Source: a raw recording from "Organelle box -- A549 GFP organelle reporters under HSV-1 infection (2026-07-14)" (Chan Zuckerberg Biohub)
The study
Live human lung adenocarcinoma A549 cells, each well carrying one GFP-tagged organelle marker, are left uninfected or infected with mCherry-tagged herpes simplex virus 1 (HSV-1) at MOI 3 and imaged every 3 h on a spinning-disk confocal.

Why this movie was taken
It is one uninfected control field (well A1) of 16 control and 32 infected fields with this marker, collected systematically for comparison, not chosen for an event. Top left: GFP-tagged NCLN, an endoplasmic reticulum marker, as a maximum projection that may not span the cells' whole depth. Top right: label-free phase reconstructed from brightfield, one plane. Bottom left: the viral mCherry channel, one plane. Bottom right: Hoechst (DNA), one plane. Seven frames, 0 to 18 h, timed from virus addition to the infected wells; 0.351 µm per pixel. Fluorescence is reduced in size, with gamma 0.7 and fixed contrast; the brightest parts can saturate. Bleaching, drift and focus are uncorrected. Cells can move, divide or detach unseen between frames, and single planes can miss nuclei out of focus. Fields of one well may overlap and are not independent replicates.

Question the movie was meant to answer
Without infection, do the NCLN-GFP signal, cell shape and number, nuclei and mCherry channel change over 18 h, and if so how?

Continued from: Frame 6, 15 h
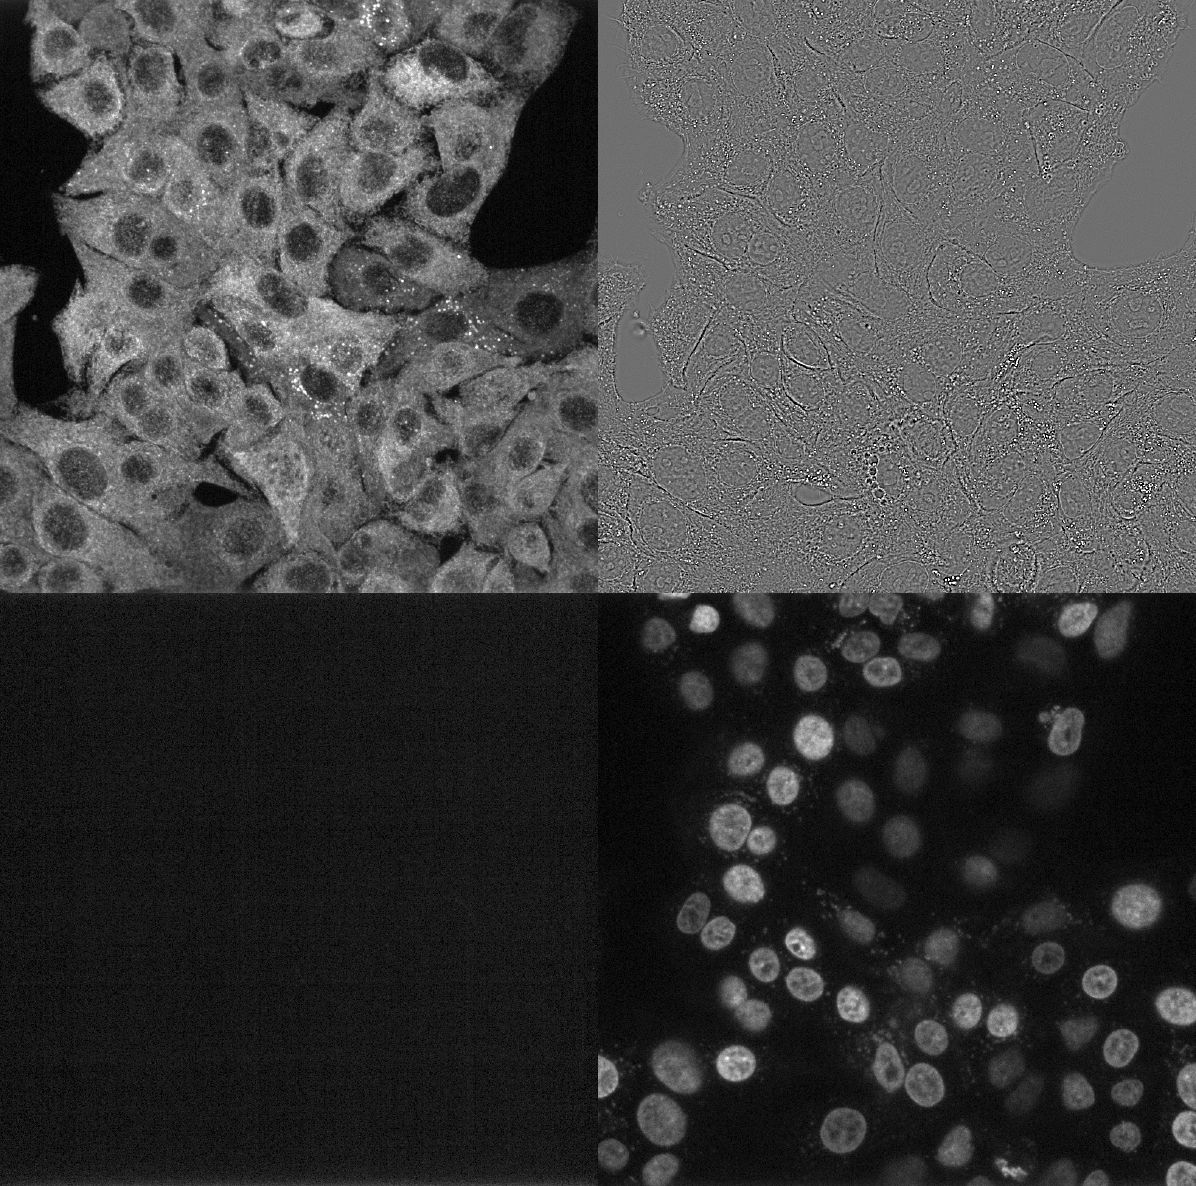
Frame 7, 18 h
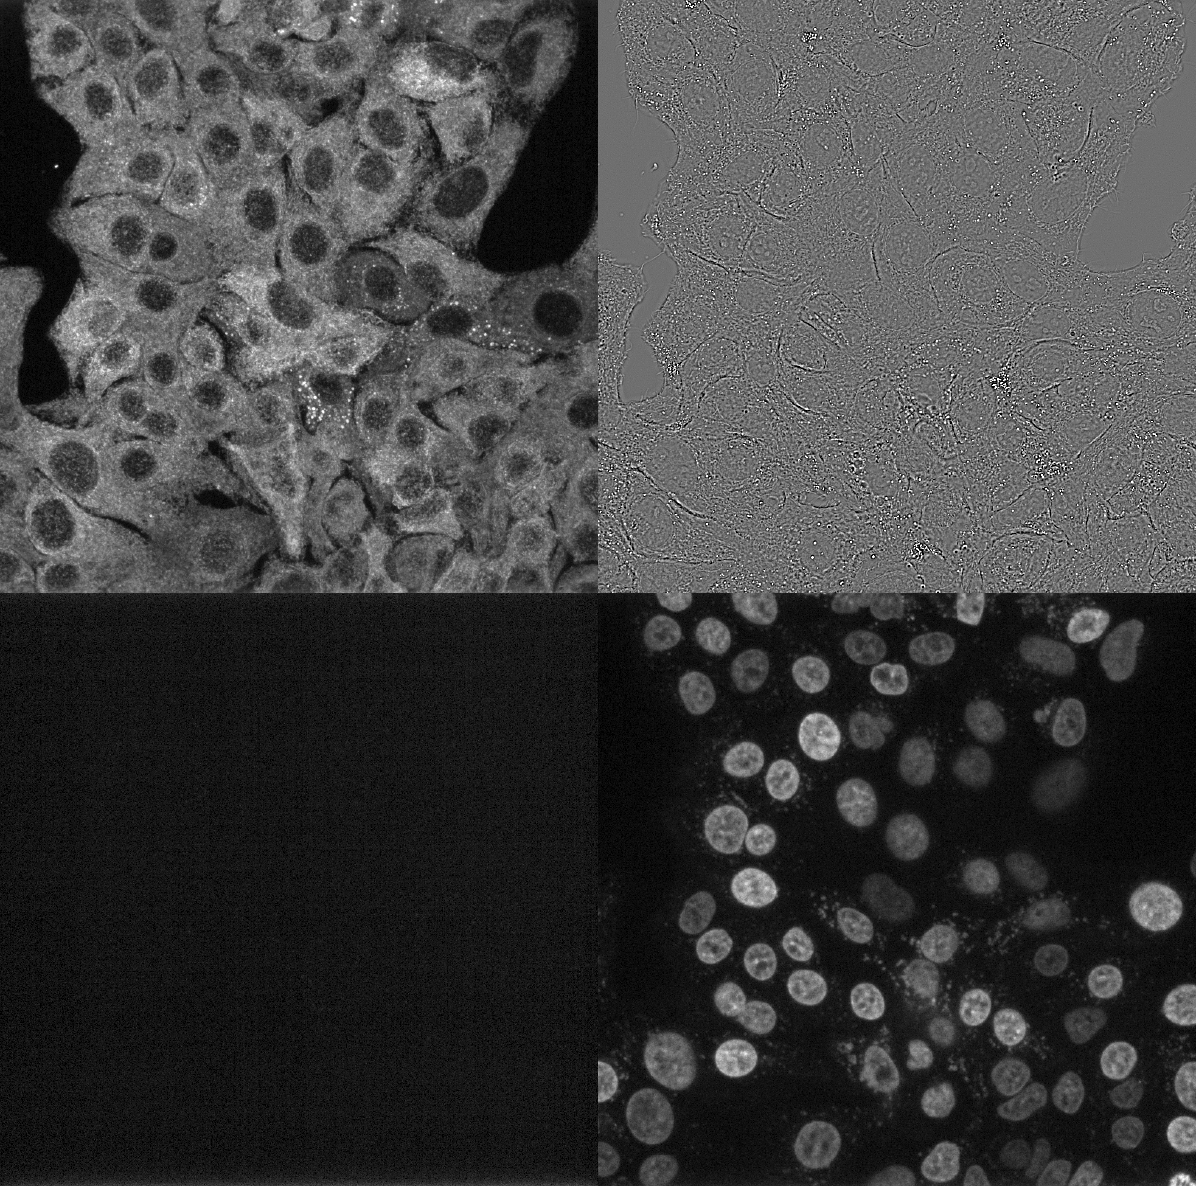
The uninfected cells keep completing divisions. At the lower edge, one small round and one slender nucleus have replaced the ragged chromatin mass, so chromosome segregation probably finished. The compact upper-left nucleus has enlarged and dimmed, as expected of a daughter decondensing its chromatin. Beside the vacuolated cell, three small nuclei occupy the place of two, probably another division. At the lower-right corner a nucleus has become bright and ragged, so a new mitosis is probably beginning. About 80 nuclei are now visible, against roughly 60 at the start. Proliferation explains much of this rise, although several faint nuclei and Hoechst specks have sharpened together, suggesting a focus shift.

Margin cells have narrowed the left channel further, to about 9 µm at its middle, and the small gap below is closing. One puncta-rich central cell has narrowed, gathering its NCLN-GFP bodies beside the nucleus, perhaps under crowding. The vacuolated cell survives, and the creased nucleus keeps its small DNA bodies, supporting micronuclei.

Over 18 h, cells spread from about 71% to 90% of the field. ER organisation persisted, but typical NCLN-GFP signal within cells fell by nearly a fifth and nuclear Hoechst signal by about half. Bleaching, dye loss or focus could cause both, so neither shows less ER or DNA. mCherry stayed at background. Neither division nor patchy puncta requires infection.

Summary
These uninfected A549 cells spent 18 h dividing and spreading while keeping an organised ER. NCLN-GFP marked ER throughout the cytoplasm around darker nuclei. Cells rounded and pulled in their margins to divide, and their daughters rebuilt interphase nuclei and respread. A metaphase plate at 3 h had given way to two interphase neighbours by 6 h. A plate at 9 h was followed by two daughters at 12 h, and condensed chromatin at 15 h by small nuclei at 18 h. At the 9 h metaphase the ER stayed around a darker central zone, which fits the membrane-poor zone known around mitotic spindles [PMC9066052]. Other divisions were inferred from nuclear replacement in every interval. Margin cells advanced over open substrate throughout, raising cell cover from about 71% to 90% of the field, and interior cells became more crowded. Visible nuclei rose from roughly 60 to 80. One vacuolated cell became tapered but stayed attached, and no clear death was seen. mCherry stayed at background.

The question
Mostly answered for this field. The ER pattern persisted, but typical NCLN-GFP signal within cells drifted down by about 18%, while its total over the field changed little because cells covered more area. Single cells brightened, and some gained or redistributed puncta without a lasting rise in puncta number. Cell shape changed through mitosis, spreading and crowding (0–18 h). Nuclear number rose, and nuclei passed through condensed and decondensed states (3, 6, 9, 12, 15 and 18 h), but focus shifts and cells crossing the field edge make the gain approximate. Median nuclear Hoechst signal fell by about half, most steeply from 0 to 3 h. Three other control fields, one in this well and two in another, also gained cells and cover and dimmed similarly (NCLN-GFP by 22–28%, Hoechst by 44–47%), so this drift is a shared baseline that infected wells must be judged against. Bleaching, dye loss, dilution by growth and focus cannot be separated here, so a constant or falling NCLN abundance is unproven. Absence of mCherry above background is the clearest result: an infected field shows it in cells from 6 h.

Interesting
1. NCLN-GFP puncta marked only some cells and apparently passed through division (0–18 h). They coincided with Hoechst specks more than chance at 0, 6, 12 and 18 h, but not at 3, 9 and 15 h, when nuclei were softer in focus. They could be lysosomes, ER-derived bodies or autofluorescence. Persistence is likely; identity is unknown. Untagged cells would test autofluorescence, LAMP1 and LC3 would test lysosomes and autophagy, and bafilomycin would test turnover.

2. The upper-right lobed nucleus became oval and creased. Small DNA bodies lay beside it at 0 and 6 h and again at 12–18 h, but none was distinct at 9 h. This suggests an earlier faulty division leaving micronuclei, with moderate confidence. Z-stacks with lamin B1 and cGAS staining could distinguish micronuclei from nuclear lobes.

3. One large and one small nucleus at the left margin stayed side by side from 0 to 18 h, with no division seen. From 6 h no boundary is visible in the ER signal between them, although one separates them from the cell below. They may share a cytoplasm after unequal chromosome segregation, or be two closely attached cells; confidence is low. A membrane stain would settle this, and DNA content or chromosome FISH would test unequal inheritance.

